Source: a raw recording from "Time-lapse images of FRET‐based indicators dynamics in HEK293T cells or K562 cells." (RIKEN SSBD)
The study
Clustered protocadherins are cell-surface adhesion proteins involved in neuronal self-recognition. The authors test FRET-based indicators of protocadherin binding between cells, comparing original with optimized linkers and matched with mismatched pairs.

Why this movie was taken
It is one of several recordings of a matched pair with optimized linkers. Two separately transfected, live HEK293T populations were co-cultured and imaged 24 h later. Both express a mouse protocadherin chimera (γB2 with EC2-EC3 from γA3) lacking the intracellular domain; one carries the donor mTurquoise2 in EC1, the other the acceptor Venus in EC5. Top, cyan: donor (405 nm excitation). Bottom, yellow: Venus excited directly at 515 nm, not a FRET channel. Both panels show the same 27.6 x 7.2 µm field. Single confocal plane, 60 frames about 1.03 s apart, 0 to 60.9 s. Between frames 10 (9.2 s) and 11 (10.3 s), a 515 nm pulse was aimed at an undrawn 2.8 µm circle, about 18% from the left and 48% from the top of each panel. Lightly smoothed, enlarged 3x, fixed contrast per channel, no drift or fading correction. Temperature unknown.

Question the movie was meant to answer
Does donor signal at the contact change when Venus is bleached locally, and how does each channel behave inside and outside the targeted spot over the following minute?

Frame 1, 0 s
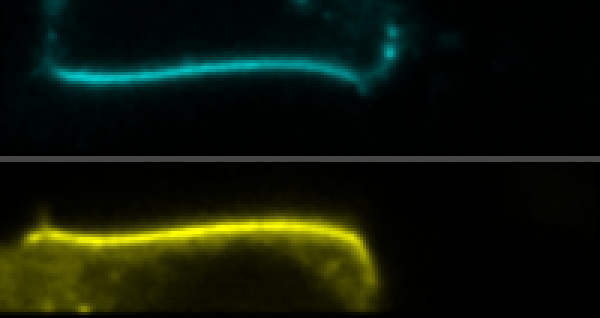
Two HEK293T cells meet along a shared border, and each displays the same protocadherin chimera, the upper cell tagged with mTurquoise2 and the lower with Venus. In structural work, clustered protocadherins bind across cells head to tail through EC1-EC4, with EC2-EC3 largely setting partner specificity. Matched binding should therefore bring the donor in EC1 of one molecule close to the acceptor in EC5 of its partner, allowing FRET to quench mTurquoise2. Destroying Venus locally should then release donor fluorescence there, while any return of Venus would report exchange of bleached for intact molecules.

Before the pulse, the contact is already established: both proteins line it in continuous, matching bands. mTurquoise2 is much weaker along most of the donor cell's free sides, apart from bright puncta near one end of the contact, which suggests that trans binding has trapped it at the border. Venus is also strongest there, though it continues around the acceptor cell's edge. The diffuse Venus inside that cell is probably protein in the ER and secretory pathway, and the darker interior may be the nucleus. Co-enrichment fits adhesion but does not prove FRET, since this Venus is excited directly; the donor's response to bleaching is the test.

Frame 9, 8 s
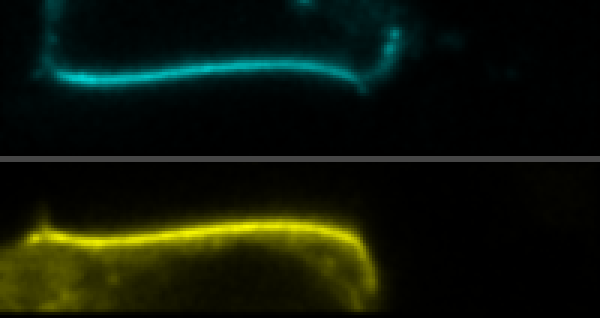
The adhesive contact is at steady state in these last seconds before the pulse. Both protocadherin bands keep their position, length and continuity, so neither cell is visibly spreading or pulling away. mTurquoise2 along the border only flickers by about 1%, with no sustained rise, which gives the baseline for judging any donor release.

Venus dims steadily along the contact, by about 8% in 9 s, while the large internal pool near one end of the contact holds its level. Because donor at the same border stays constant, the contact Venus is probably bleaching under the imaging light rather than being lost from the adhesion. The internal pool may be spared because intact protein moves in from outside the focal plane. Later recovery must be read against this fading.

On the donor cell's side near one end of the border, the puncta shift, blur into a strand by about 5 s and dim, then show as separate spots again by 8 s. A bright Venus spot deep in the acceptor cell travels about 1 µm into the brighter internal pool and loses contrast there. These are probably mobile membrane folds or vesicles, so they contrast with the stable contact but do not measure binding.

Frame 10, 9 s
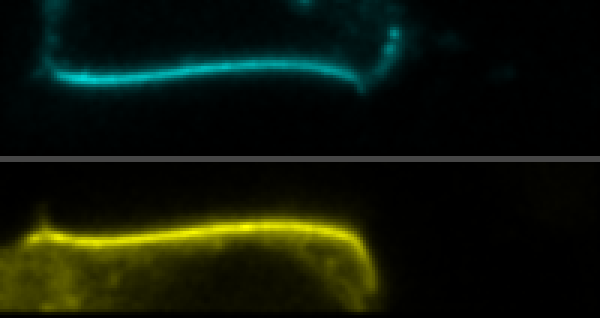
The contact is still at steady state in this last frame before the pulse. Both protocadherin bands remain unbroken and in register, including the stretch near one end of the border where the 515 nm light will be aimed. mTurquoise2 along the border as a whole is unchanged from a second ago, so there is no sign of donor release yet. Venus patches shift slightly in brightness along the band without any lasting gap, and the internal Venus pool keeps its pattern. A sharp local change in the next frame could therefore be attributed to the pulse rather than to a contact already rearranging.

The donor puncta on the cell's side remain two distinct spots, so their earlier blurring into a strand was temporary. Membrane folds or vesicles moving through the focal plane would probably explain this, and it says little about trans binding.

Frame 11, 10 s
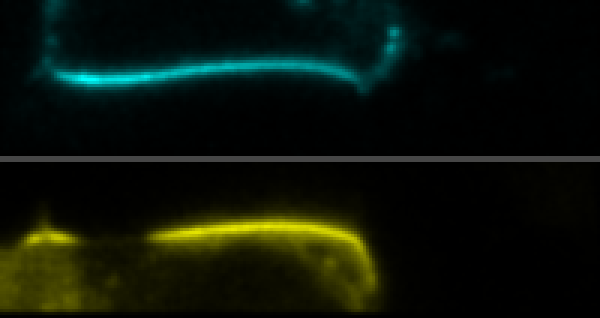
The pulse has destroyed Venus in the targeted stretch, and mTurquoise2 directly opposite has brightened by about 21%, as expected if donor and acceptor were close enough for FRET. The Venus band now has a gap about 3.7 µm wide at half depth, and the donor rise covers nearly the same stretch. The donor band stays continuous and in place, so the contact has lost fluorescence rather than adhesion. Donor farther along the border changes by no more than about 2%, and the local rise far exceeds the earlier flicker.

Because each cell carries only one tag, this dequenching points to proximity between the two membranes, consistent with matched trans binding. Bleached Venus can sometimes turn into a cyan-emitting product, but the acceptor cell's internal Venus also dims beneath the contact with almost no donor gain beyond blur from the contact, which argues against that here. Yellow light can also brighten some cyan proteins directly, by 10-15% for CFP and Cerulean in one study (PMC3072413). That possibility, and specific binding, need the mismatched pair for comparison.

The gap's flanks are sharp although Venus just beyond them loses some signal too, so little intact Venus has moved in within this first second.

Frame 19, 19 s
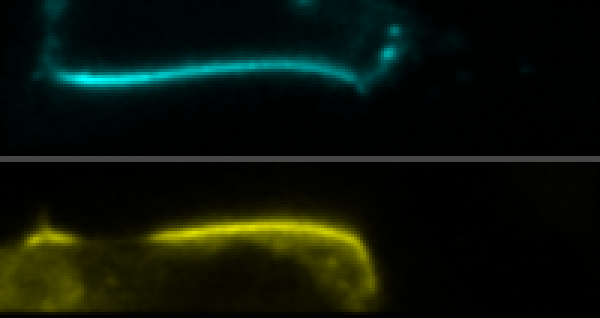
The contact is holding its molecules in place. About 9 s after the pulse, the Venus gap remains almost as wide and dark as before, still below 15% of its starting level, with flanks that have not moved inward. A freely diffusing membrane protein would typically have begun to fill such a gap by now, so most Venus-tagged protocadherin here is probably slowed or immobilised. This chimera lacks its intracellular domain, so ectodomain arrays are one candidate: γB4 lacking that domain forms an ordered zigzag between transfected cells (PMC11830823). The movie does not show which interaction is responsible.

mTurquoise2 opposite the gap stays about 23% above its level before the pulse, as expected if dequenched donors still lack intact Venus nearby.

Inside the acceptor cell, Venus beneath the gap partly refills within these seconds, from about half to about 60% of its earlier ratio to the brighter pool beside it. Internal Venus is therefore mixing faster than contact Venus, probably through the ER. The brighter pool still ends at a sharp boundary, which was already there before the pulse and is not simply the bleach edge. The unbleached Venus band also dims slowly, consistent with continued imaging bleach.

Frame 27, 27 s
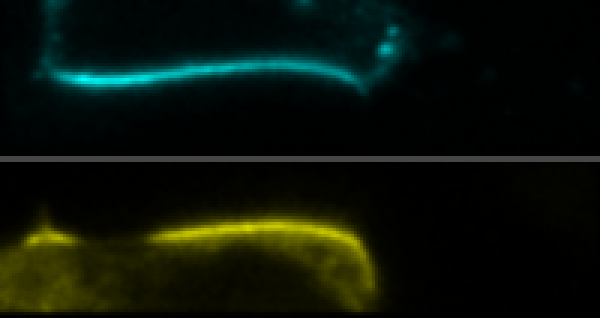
The contact is still barely exchanging Venus-tagged protocadherin. About 17 s after the pulse, the gap keeps nearly its full width and darkness, and its flanks have not visibly advanced, so the immobile fraction inferred earlier looks large and persistent. Swapping of partners within the contact could still occur, provided that bleached molecules stay in the same stretch.

mTurquoise2 opposite the gap remains about 20% above its level before the pulse, a little below its peak. This indicates that few intact acceptors have returned, but it does not show that the same donors have stayed: a donor arriving from elsewhere would also be unquenched beside bleached partners.

Inside the acceptor cell, Venus beneath the gap rises a little further relative to the brighter pool, which itself dims, so contrast between them falls. The boundary shifts slightly toward the brighter side but stays sharp. Internal Venus is thus exchanging to some extent, probably through the ER, without the two regions merging, while the contact pool stays put. Dimming of the unbleached Venus band, now to about 80% of its earlier level, still fits imaging bleach, as its shape and position hold.

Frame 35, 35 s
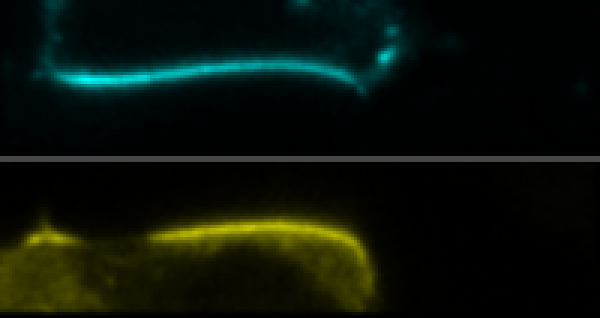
The contact is still locked in place about 25 s after the pulse. The Venus gap has not visibly narrowed or filled, and mTurquoise2 opposite it remains about 20% above its level before the pulse. That match between persistent acceptor loss and persistent donor release continues to favour FRET relief over a transient response to the pulse, though donor level alone cannot show whether partners have swapped.

Inside the acceptor cell, the brighter Venus pool beside the bleached region fades further, while Venus beneath the gap no longer gains on it clearly. A faint speck beneath the gap sits where one was visible before the pulse, so it is probably a slow-moving compartment rather than a carrier in transit, and it brings no detectable Venus to the contact. The unbleached Venus band also dims, in keeping with ongoing imaging bleach.

One donor punctum on the cell's free side drifts steadily about 0.35 µm toward the end of the contact without reaching it. It is probably a membrane fold, vesicle or protein cluster moving along the edge, so material there is more mobile than Venus at the contact.

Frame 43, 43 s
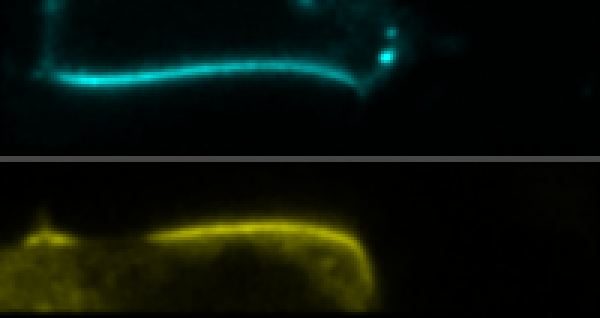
The contact still shows almost no exchange about 33 s after the pulse. The Venus gap keeps close to its full width and stays dark, and any inward shift of its flanks is too small to separate from flicker. mTurquoise2 opposite stays nearly 20% above its level before the pulse, slightly below its first peak. Donor release has thus lasted as long as the acceptor loss, and the small decline could be donor bleaching as readily as re-quenching. Slow trading of neighbours within the contact would still go unseen.

The acceptor cell's interior keeps two distinct regions. Contrast between the brighter pool and the bleached side has fallen, yet the boundary is as sharp as it was before the pulse, so the two regions are not freely merging. The speck beneath the gap stays faint and almost in place, without adding Venus to the contact. The intact Venus band dims further, to about 70% of its earlier level, without much change in shape, as expected from imaging bleach.

The donor punctum that had been drifting toward the end of the contact has stalled and become compact and brighter, so its movement was not sustained delivery to the border.

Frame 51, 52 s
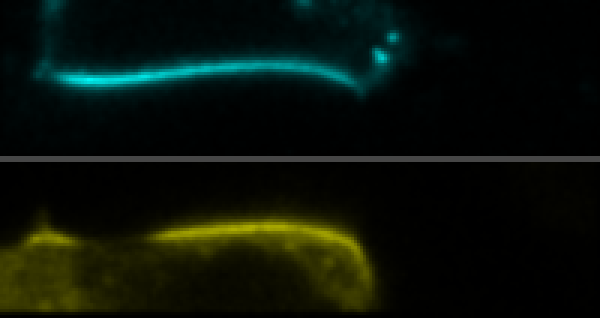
The contact still exchanges little Venus about 42 s after the pulse. Venus has not visibly refilled the gap, and both flanks hold their positions while the intact band dims to about two thirds of its earlier level. mTurquoise2 opposite the gap stays nearly 20% above its level before the pulse, without a step back toward its quenched level, so most donors there still lack intact acceptors nearby. This strengthens the case for a large slow or immobile Venus pool, without showing whether trans binding, cis contacts or something else holds it. Bleached partners could still be swapping locally.

Inside the acceptor cell, a brighter Venus pool still ends at a distinct boundary beside the bleached region, and the difference between them has almost stopped changing, so internal mixing is partial. The same faint speck persists beneath the gap without adding Venus to the contact.

On the donor cell's free side, the larger punctum shifts roughly 0.25 µm inward between about 46 and 50 s while still compact, and only then elongates and dims. It is probably a fold or vesicle changing shape or leaving focus; endocytosis is possible but unproven.

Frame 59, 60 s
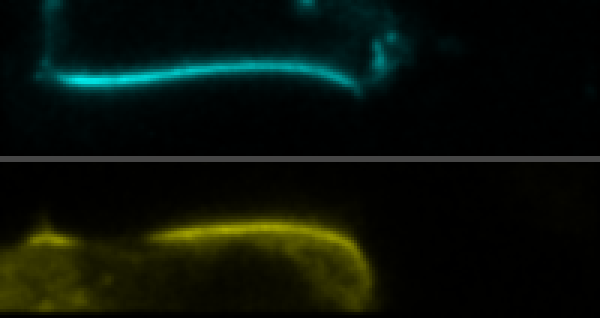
The contact ends the recording with the bleached stretch still unrepaired, about 50 s after the pulse. The Venus gap keeps nearly its full width, and mTurquoise2 opposite it is still about 16% above its level before the pulse, down gradually from a peak of about 23%. Donor bleaching could cause that decline: Venus elsewhere on the contact has faded to about 60%, yet donor there has barely risen, so some donor loss may be cancelling the expected dequenching. Slight re-quenching is also possible. Lasting acceptor loss and largely lasting donor release in the same place fit FRET across matched trans pairs in a contact that exchanges little Venus with its surroundings. Whether matching is required still depends on the mismatched pair.

Inside the acceptor cell, the boundary of the brighter Venus pool is as sharp as before, and the speck beneath the gap persists almost in place without visibly feeding the contact. Internal mixing remains slow and incomplete.

On the donor cell's free side, the larger punctum alternates between compact and elongated, compacting again near 57 s before stretching into a short strand. The earlier elongation was therefore reversible, which favours a flexing membrane fold over endocytosis.

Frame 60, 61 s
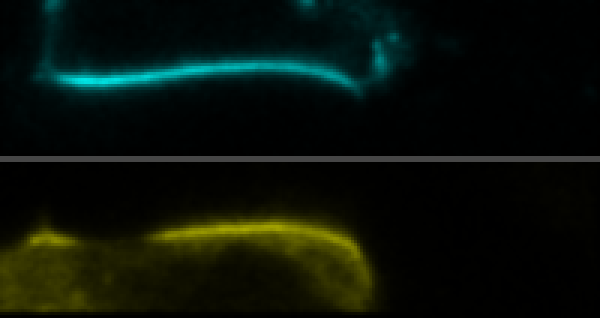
The contact does not change visibly in this last second. About 51 s after the pulse, intact Venus still has not refilled the gap, its flanks hold their positions, and mTurquoise2 opposite remains above its level before the pulse along an unbroken donor band. Small brightness shifts along both bands are no larger than earlier flicker, so the reading stands: donor release outlasts the minute along with local acceptor loss, as expected for FRET across trans pairs in a slowly exchanging pool. One minute is too short to tell very slow turnover from none.

Inside the acceptor cell, the boundary of the brighter Venus pool and the speck beneath the gap are still in place, so neither has dispersed since the pulse. On the donor cell's free side, the larger punctum is still a short strand, consistent with a flexing fold.

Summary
Two HEK293T cells adhere through matched protocadherin chimeras, one tagged with mTurquoise2 and the other with Venus. Both proteins are concentrated along the shared border, as expected if trans binding traps them there. From 0 to 9.2 s the contact is stable, apart from about 8% Venus dimming that probably reflects imaging bleach.

By 10.3 s the pulse has erased Venus from a gap about 3.7 µm wide at half depth. mTurquoise2 directly opposite brightens by about 21% while its band stays continuous, so the membranes probably remain joined and the donor has lost its quencher. Through 60.9 s the Venus gap barely refills, and the donor gain declines only from about 23% to 16%. Most contact Venus therefore exchanges little with neighbouring stretches; ectodomain contacts may hold it, but this movie does not show the cause.

Inside the acceptor cell, Venus beneath the gap partly refills within about 10 s, then nearly levels off. The boundary with the brighter pool was present before the pulse and stays sharp. Donor puncta on the free side keep moving and changing shape, while the contact holds its position.

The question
This movie answers it clearly for the direction and place of the response. Between 9.2 and 10.3 s, Venus disappears from the targeted contact and mTurquoise2 rises opposite it. Inside the spot, Venus stays below 15% of its starting level, and donor is still about 20% up at 27 s and 16% up at the end. Outside it, contact Venus fades to about 60% while donor stays within a few percent. That makes donor bleaching a likely reason for the slow decline inside, though slight re-quenching cannot be excluded.

It answers only partly whether this is FRET from specific binding. Tags on separate cells and the near absence of donor gain over bleached internal Venus support FRET across the contact. Yellow light can brighten some cyan proteins directly (PMC3072413), so the mismatched pairs matter. In two mismatched recordings from this dataset, donor in the spot rose by only about 1% and 6%, against 21% and 10% in two other matched ones. This supports specificity, but four recordings are few and donor level at the contact varied.

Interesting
1. Contact Venus stays almost immobile for about 51 s although the chimera lacks its intracellular domain. Ectodomain arrays could restrain it: γB4 lacking that domain forms an ordered zigzag between cells (PMC11830823). However, Venus gaps in the two mismatched recordings also stayed dark, so matched trans binding may not be needed. I am confident of the slow exchange, not of the cause. Bleaching a free edge, testing cis-interface mutants and imaging for many minutes would help.

2. Internal Venus keeps a brighter region beside the bleached zone to the end. The same boundary was already present at 0 s and never widens, so it probably reflects ER distribution, or even an overlapping cell, rather than slow mixing alone. I am fairly sure it is not just the bleach edge; an ER marker, a membrane dye and z-stacks would identify it.

3. Donor puncta near one end of the contact separate, blur, compact and stretch within seconds. Flexing membrane folds are my best guess, with moderate confidence; mobile protein clusters or vesicles remain possible. A membrane dye with fast z-stacks, plus surface-only labelling, could tell them apart.

